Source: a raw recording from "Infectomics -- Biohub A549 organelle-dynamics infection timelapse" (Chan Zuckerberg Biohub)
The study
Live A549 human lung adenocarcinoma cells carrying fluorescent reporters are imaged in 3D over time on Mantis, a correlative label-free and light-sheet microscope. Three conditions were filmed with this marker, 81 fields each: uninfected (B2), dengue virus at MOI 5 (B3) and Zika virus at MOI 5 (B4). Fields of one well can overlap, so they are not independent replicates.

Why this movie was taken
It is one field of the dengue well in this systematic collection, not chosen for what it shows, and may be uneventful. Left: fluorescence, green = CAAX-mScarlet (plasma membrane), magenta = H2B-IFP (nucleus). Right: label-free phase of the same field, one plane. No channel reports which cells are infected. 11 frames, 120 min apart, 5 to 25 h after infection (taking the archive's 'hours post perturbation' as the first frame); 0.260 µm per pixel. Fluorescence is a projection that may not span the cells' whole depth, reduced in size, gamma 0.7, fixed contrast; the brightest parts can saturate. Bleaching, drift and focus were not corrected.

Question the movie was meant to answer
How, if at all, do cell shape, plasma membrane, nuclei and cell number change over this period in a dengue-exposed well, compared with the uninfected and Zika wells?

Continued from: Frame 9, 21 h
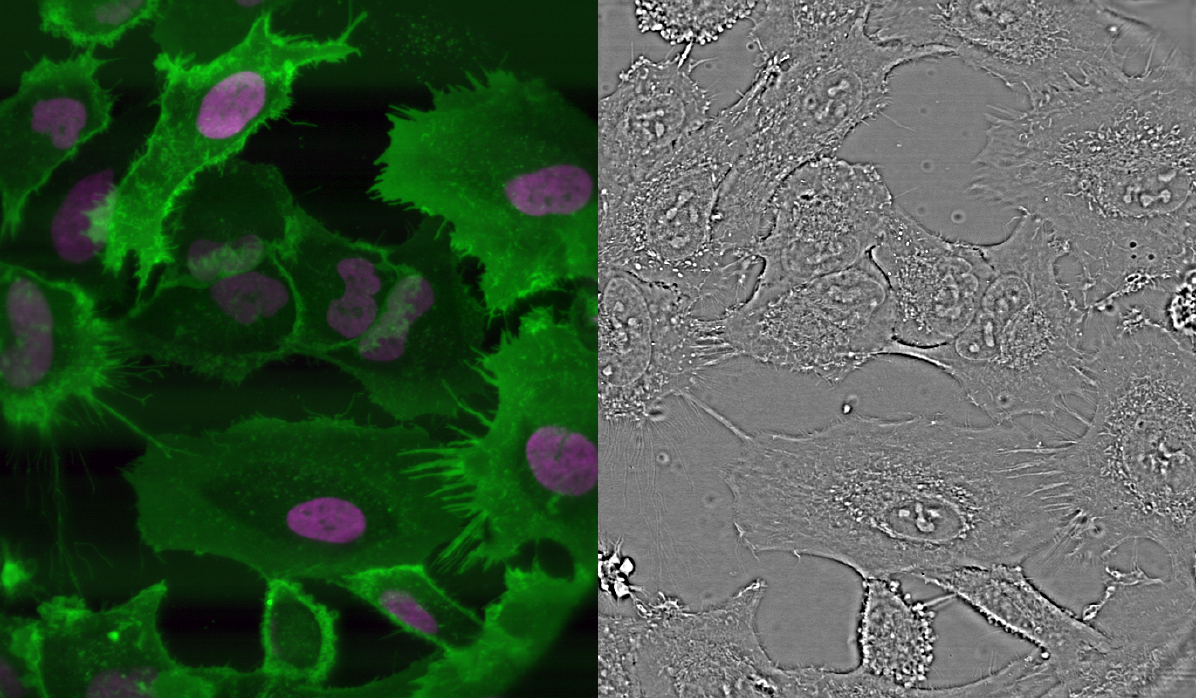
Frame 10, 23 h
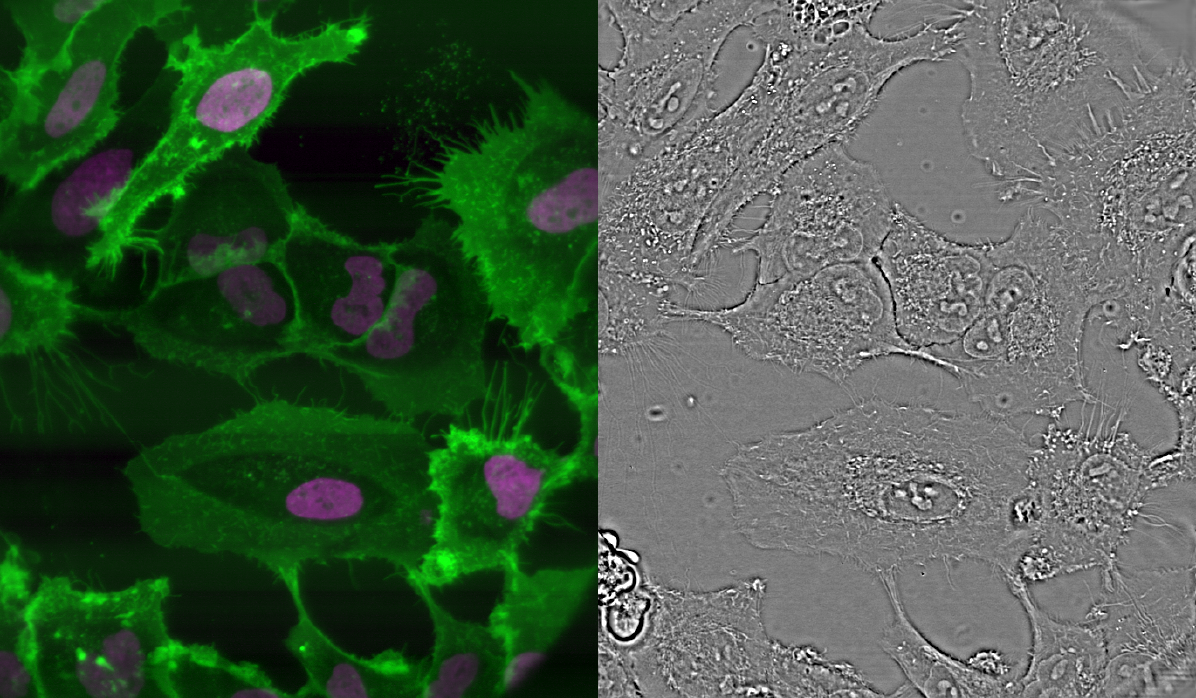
The lower-right cell has divided. Its broad sheet is replaced by a compact daughter with a CAAX-rich, ruffled border and straight retraction fibres, whose nucleus is only about 220 µm² against about 340 µm² at 19 h. A short refractile rod at the daughter's outer side leads toward the field edge, and an overlapping field shows a second compact cell with its own bright nucleus at the other end, where none lay at 21 h. The two nuclei sit on either side of the parent's former position. Mitosis itself fell between frames; H2B is already decondensed enough for phase to show nucleolus-like structure.

Beside the daughter, a small refractile body carries faint H2B, probably a chromatin-containing fragment of a dead cell, perhaps the one that broke up at the right margin. The left-margin clump now shows rounded, bleb-like vesicles, making a dying cell more likely than at 21 h. At the top edge, phase shows a cell whose cytoplasm has become a honeycomb of clear compartments between thin walls, probably vacuoles, though a perforated, retracting edge could look similar.

Two spreading cells below the central cell, each with an H2B nucleus, trail tails to it and are probably the bottom daughters. The left-hand cell's tether has released. Which of these changes matter for dengue cannot be read from this field alone.

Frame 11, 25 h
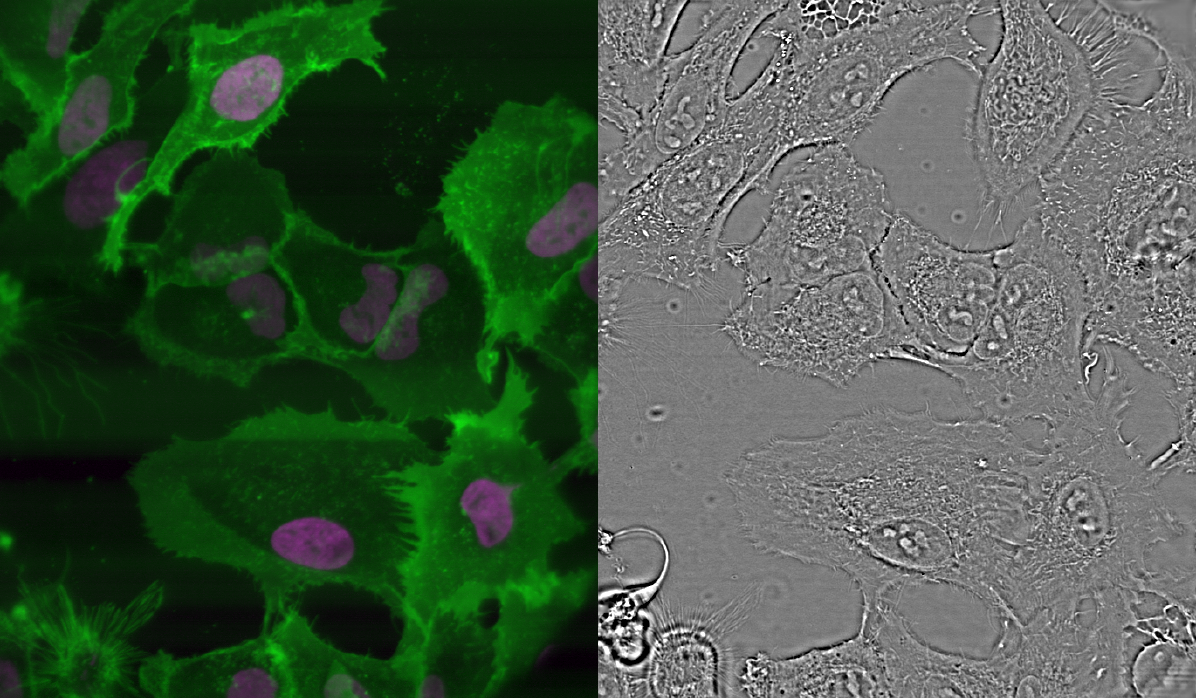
The daughter of the lower-right cell is respreading after division. Its compact, ruffled border has become a broad sheet with a new upper protrusion and a comb of CAAX-rich fingers reaching over or against the central cell. The refractile rod toward its sister persists, and its small, bean-shaped nucleus carries a faint pointed H2B extension on that side. This could be chromatin drawn out toward the bridge, or a nucleus deformed by cytoskeletal pull. The small chromatin-bearing body beside it is no longer visible; it may have drifted away or been engulfed.

At lower left, a spread cell has rounded up over radiating retraction fibres. As at 5 h, H2B is not clear enough to separate mitotic entry from detachment. The nearby marginal clump has inflated a large thin-walled blister, which strengthens the case for a dying cell. Honeycomb-like compartments persist in the top-edge cell and appear around a nucleus at the lower-right corner, so vacuolation, if that is what it is, now affects two cells. A reporter-poor cell at the top has narrowed, leaving a comb of retraction fibres.

Across 20 h, this field shows reversible reshaping, several divisions and late death. Attributing any of it to dengue requires comparison with the uninfected and Zika wells.

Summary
These A549 cells hold the substrate through adhesions and reshape by extending their edges while actomyosin contraction pulls in their rears. CAAX shows this as ruffles, fringes and retraction fibres. At 5 h one cell was rounded over such fibres, and by 7 h two daughters had replaced it. They respread unequally: the lower had largely flattened by 9 h and by 11 h had wedged between two older neighbours, separating them; the upper flattened only by 15 h. Meanwhile neighbours crawled, changed direction and exchanged territory. Several nuclei deformed and recovered; the lower-right nucleus was deeply notched at 17 h and smooth at 19 h. The bottom cell divided between 19 and 21 h, an upper-left cell probably did too, and the lower-right cell divided between 21 and 23 h, its sister lying just outside the field. By 21 h a cell at the right margin was dying with fragmented chromatin; another clump formed vesicles and then a blister. At 23–25 h honeycomb, vacuole-like compartments appeared in two cells. Another cell had rounded at 25 h. Most cells remained spread with intact nuclei.

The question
The movie answers this partly: infected cells are unmarked. Shape and membrane changed continually and mostly reversibly. Cell number gained from three divisions (5–7, 19–21 and 21–23 h) and probably a fourth (19–21 h), so proliferation continued; traffic across the edges prevents a net count. Death was late (one clear case and one probable, 21–25 h). Two uninfected fields also show ruffling, retraction fibres, mitosis and lobed nuclei, so these are not dengue-specific, and one had a refractile body early. Neither showed large blistering clumps late or the honeycomb compartments, which also occurred in a second dengue field at 23 h. One Zika field gathered several refractile clumps by 21–25 h. This makes late death and vacuole-like change the features worth testing, but so few fields cannot establish a virus effect.

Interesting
1. Both daughters and the older right-hand cell keep weak H2B and bent or lobed nuclei to 25 h. The older left-hand nucleus, equally weak, became a smooth oval (13–17 h) once the daughter separated it from its partner. Contact may therefore matter more than a shared lineage; altered lamina or chromosome content remains possible. The persistence is clear; the cause is a guess. Lineage tracking, lamin A/C staining and DNA-content measurement would test it.

2. The sisters respread several hours apart. The lower moved in between neighbours, while the upper may have inherited weaker adhesion or lacked room. I am confident of the delay, not its cause. Imaging paxillin through many divisions, in sparse and crowded fields of all three wells, would test it.

3. From 19 to 25 h, phase shows a cell at the top whose membrane and nucleus are almost absent from fluorescence, apart from scattered CAAX puncta that move with it. It probably expresses little reporter; the puncta could be its own endosomes or membrane acquired from neighbours. I am fairly sure of the mismatch. A DNA dye would test for undercounting, and co-culture with unlabelled cells would test transfer.

